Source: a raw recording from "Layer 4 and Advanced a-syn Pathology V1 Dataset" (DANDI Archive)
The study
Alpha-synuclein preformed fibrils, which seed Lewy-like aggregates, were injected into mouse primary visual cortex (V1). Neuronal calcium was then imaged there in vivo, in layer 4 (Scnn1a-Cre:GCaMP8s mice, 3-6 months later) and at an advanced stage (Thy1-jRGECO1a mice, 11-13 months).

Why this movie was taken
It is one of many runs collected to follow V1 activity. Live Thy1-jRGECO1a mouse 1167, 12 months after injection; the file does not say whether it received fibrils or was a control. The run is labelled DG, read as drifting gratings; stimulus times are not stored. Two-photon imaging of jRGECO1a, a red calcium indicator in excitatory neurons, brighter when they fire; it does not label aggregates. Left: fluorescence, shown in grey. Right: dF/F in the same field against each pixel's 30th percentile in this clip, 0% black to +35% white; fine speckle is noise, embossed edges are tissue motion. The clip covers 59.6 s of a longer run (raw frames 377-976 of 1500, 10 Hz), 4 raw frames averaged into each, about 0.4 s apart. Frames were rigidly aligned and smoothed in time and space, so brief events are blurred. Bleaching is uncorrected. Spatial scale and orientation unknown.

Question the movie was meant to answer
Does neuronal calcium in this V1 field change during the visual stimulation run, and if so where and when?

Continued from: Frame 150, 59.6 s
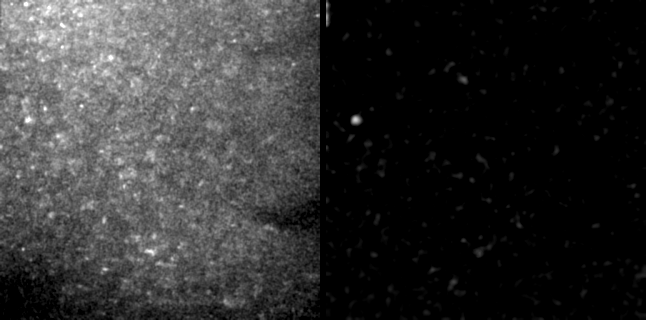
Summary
Excitatory neurons in this V1 field admit calcium when they fire; jRGECO1a binds it and brightens, then fades as pumps clear it. Two kinds of activity overlap. The first is a diffuse, field-wide signal, probably neuropil, that rises and falls by several percent about every 4 s, most clearly after 20 s (for example peaks at 20.8, 25.2, 33.2, 37.6, 40.8, 52.8 and 57.2 s). The second is sparse firing that passes between small sets of cells. A bright neuron or dendrite lies below its own baseline until about 10 s, then flares repeatedly from 11.6 s, often when the rest is dark (35.6-36.0 and 58.8 s), while the fine structures beside it stay unchanged. A mid-field cell switches on at 39.6-40.4 s, before the diffuse rise, a vessel-side neuron at 45.2-45.6 s, and one of two paired bodies fires repeatedly from 42 s to the end. The broadest recruitment, about ten spots at 52.8 s, lasts under 2 s and coincides with some brain movement.

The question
Yes, calcium signals probably change, in single cells and as a rhythm. The diffuse signal has a period of 4.04 s that holds its phase through the clip, with a swing of about 6% in its last two thirds. Three of four other grating-labelled recordings compared show a period of 3.98-4.02 s, two of them in other mice; the fourth does not clearly, and the one spontaneous run, in another mouse, does not. Residual sideways movement has no such period, and the swing is larger where tissue fluoresces more, so movement or stray screen light alone does not explain it. The likeliest reading is neuropil following the stimulation cycle, as V1 neuropil responds reliably to gratings in other work (PMC5519560). Stimulus times are missing, so this is inferred, and no single cell clearly follows the rhythm beyond its surroundings. Orientation tuning cannot be judged, nor can sparse activity be assigned to alpha-synuclein, because treatment is unknown.

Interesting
The 4-s rhythm is strong in the haze but weak in individual cells. Shared input could reach many dendrites and axons while few local neurons fire, or brief responses may be lost in averaging. I am confident in the rhythm, moderately in its visual origin. Stimulus times, a grey-screen run in this mouse and a calcium-insensitive channel would test it.

The bright object could be an overactive neuron, or a process with high resting calcium. Its neighbours do not change as it flares, so confidence in real calcium change is moderate to high; what it is remains unknown. A volume image would show it. In another fibril-seeded model, layer 2/3 cells of somatosensory cortex were more active (PMC8643497), but one object in an animal of unknown treatment cannot be linked to that.

The paired bodies change roles: one is active mainly at 14-26 s, the other from 42 s on, with both briefly raised near 53 s. They could be neurons with different tuning or inputs. Confidence is low; repeated runs with stimulus times would test it.

